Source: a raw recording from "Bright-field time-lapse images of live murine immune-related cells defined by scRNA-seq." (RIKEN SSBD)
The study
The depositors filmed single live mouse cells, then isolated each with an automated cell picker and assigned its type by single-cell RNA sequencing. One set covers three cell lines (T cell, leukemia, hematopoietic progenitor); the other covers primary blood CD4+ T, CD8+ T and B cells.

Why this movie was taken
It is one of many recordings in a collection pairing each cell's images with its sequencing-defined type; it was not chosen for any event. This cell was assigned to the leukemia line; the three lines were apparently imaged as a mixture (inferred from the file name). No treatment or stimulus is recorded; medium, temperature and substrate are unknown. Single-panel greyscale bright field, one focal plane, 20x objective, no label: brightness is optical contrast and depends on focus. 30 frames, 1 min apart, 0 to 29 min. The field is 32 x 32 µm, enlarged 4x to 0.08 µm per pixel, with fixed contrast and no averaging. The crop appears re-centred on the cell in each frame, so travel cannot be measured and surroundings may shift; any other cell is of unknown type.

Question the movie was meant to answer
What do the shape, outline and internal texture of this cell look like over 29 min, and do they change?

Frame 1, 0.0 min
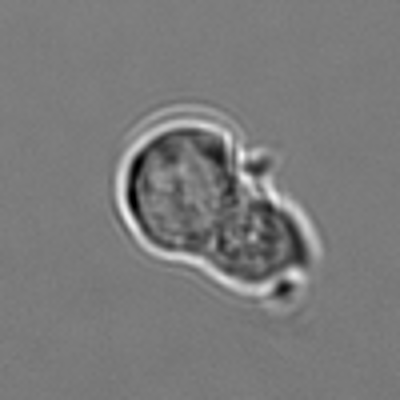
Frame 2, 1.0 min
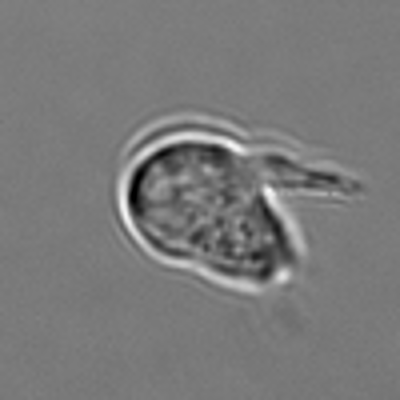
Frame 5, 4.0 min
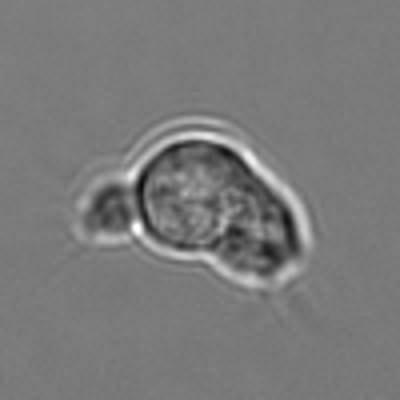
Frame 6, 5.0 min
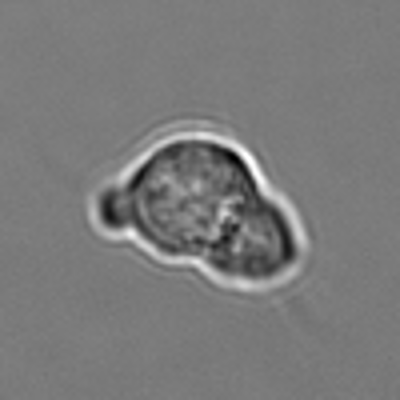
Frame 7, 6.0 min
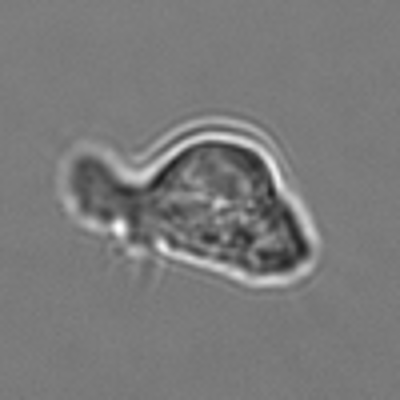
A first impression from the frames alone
The waist may pass backward through the cell in two cycles, emptying the rear lobe each time. In the frames, the waist starts near mid-cell and by 7-8 min sets off only a compact rear lobe. A mid-cell notch then appears at 9-11 min. From 13 to 28 min the part behind the waist shrinks from about 7-8 µm to a small cap, and by 29 min it is gone. My earlier notes treated this as one waist tightening and relaxing in place. Lymphocytes are known to crawl through constriction rings that stay roughly still on the substrate while the cell passes through. The inference is that this leukemia-line cell does something similar, with each cycle moving cytoplasm forward. Bending around a stiff nucleus, or tilt, could look the same.

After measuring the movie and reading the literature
Rear lobe shrinks as cell tail catches waist
In one crawling mouse leukemia cell, the part behind a pinched waist became smaller in outline over about 14 minutes as the tail caught up with the waist, but the waist itself also moved forward and did not act as a fixed ring.

What could not be tested comes first. There is no height, nucleus or myosin signal, so loss of rear volume and ring contraction are untested. This is one cell, with notches picked by hand and not blind, and 0 of 5 other movies repeated it.

The first reader saw a waist pass backward through the cell twice, emptying the rear each time, and suggested a ring that stays still on the dish. In 1 of 2 episodes the shrinking is clear: from 13 to 27 min the rear outline falls from 34 to 12 um2, its share of the cell from 0.33 to 0.13, and waist-to-tip distance from 6.4 to 3.2 um. It is not smooth: area rises at 15-18 min and again at 28 min, and loss of the waist rests on the 29 min frame. The first episode falls from 37 to 18 um2 but noisily, and never empties. Nor is it one waist: the tail jumps forward at 7-9 min, and a new notch appears about 7 um ahead on one flank.

The crop follows the cell, but the faint background can be registered (203 pairs, median residual 0.13 um). The trailing fibre supports this across the travel direction only; along it, stage error or a camera-fixed pattern remains possible.

In that frame the waist is not fixed. Over 12-27 min it moves 0.34 um/min, against 0.45 for the tip and 0.51 for the centroid. The tip is faster than the waist in 4 of 4 windows, beyond two standard errors in 2; at 12-17 min the waist does not lag the centroid. The lower notch lags the cell at 16-23 min, but at 12-17 min it moved as far as the centroid, so one-flank anchoring is weak. At 0-7 min a nearly fixed waist remains possible (net 1.1 um; fit about 1.5 um), with a partly hidden notch.

Leukemia plate8_5 offers a contrast: knob length 4.1-5.3 um in 12 frames, with the neck carried forward. But its earlier knob goes out of view at about 8-11 min, which shows that tilt could mimic emptying.

Single-plane imaging could therefore produce part of the area fall; cropping hides travel but does not change outline, and no averaging was applied.

The simplest account is ordinary amoeboid crawling, with the tail catching up with a slower waist. The nearest opened paper, PMC2276041, describes hand-mirror lymphocytes with a 3-5 um uropod; what is left is a measured time course in one leukemia-line cell. The record reports none of this.

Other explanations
1) Ring nearly fixed to the dish (about 15%). For: 0-7 min waist net 1.1 um (fit 0.22+-0.05 um/min, so about 1.5 um). The matching net figures of 4.5 um for tip and 4.6 um for centroid are inflated by the tail bleb at 0 min (about 3.4 um for the tip from 1 min) and by the front protrusion at 6-7 min. Against: the fit is not zero; 12-27 min waist 0.34+-0.02 um/min; upper notch 0.47+-0.03 keeps pace with the tip. One-flank anchoring (lower notch 1.0 um at 16-23 min against centroid 3.5 um) depends on the window: 17-23 min gives 1.4 against 3.4 um, and at 12-17 min the lower notch moved 2.1 um while the centroid moved 1.8 um. The lower notch's stillness at 9-16 min is uninformative because the cell hardly moved.
2) Rear lobe tilting or lifting out of plane (about 15%, can be added to any). For: no height data; plate8_5 loses its knob from view and shows it again; the front lobe here goes out of focus at 9-11 and 16-18 min. Against: the rear stays in focus and the fall is gradual over 14 min. The volume figures of a check (about 155 to 58 um3) assume an ellipsoid and are not a test.
3) Bending around a stiff nucleus or during a turn (about 10%). For: the front turns at 19-22 min and the flanks differ. Against: notches on both flanks at 13-17 and 23-27 min. Nucleus not resolved, so untested.
4) Mask, focus or registration artefact as the whole cause: unlikely for area (length and share agree), possible for the dish speeds.

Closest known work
Nearest opened: PMC2276041, review of T cell migration: 'hand-mirror' shape, uropod 3-5 um long, and constriction rings in neutrophils caused by narrow matrix pores. Same: bilobed shape and size of rear. Differs: 3D matrix, T cells, no rear-lobe area over time in the passages read.
PMC9090490 (opened): T cells in 3D alternate uropod retraction and front extension about every 100 s. Same: two-phase cycle. Differs: much shorter period, no waist tracking in the passages read.
PMC9763939 (opened): leukemic B-cell lines with pronounced uropods under confinement. Differs: human cells, no waist dynamics in the passages read.
PMC11142150 (opened): model of amoeboid cells as bilobed with a mid-cell convergence zone. Differs: model, Walker cells.
PMC4328143 (opened): stable-bleb cells with belt-like cortical constriction. Differs: zebrafish progenitors.
PMC11068741, PMC4522647, PMC8253594: abstracts only, not opened; leader-bleb migration.
Classical lymphocyte constriction-ring work is from memory, not opened (one attempted id was not in the collection).
Left as new: only a measured time course of rear-lobe outline and waist position in one leukemia-line cell.

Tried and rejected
Tests the claim needs that could not be run: 3D volume, myosin or nuclear label, myosin inhibition, uncropped recording, blind repeat picks. Minimum-chord neck detection missed the visible waist, so its negatives were not used. Automatic concavities gave several candidates per flank, so were only a check. plate13_40 registration failed; plate8_5 registration breaks at 21-22 min, so only 13-20 min was used for travel, with one good link for the frame at 17 min. Searches for substrate-fixed constriction rings gave no direct measurement in open papers.

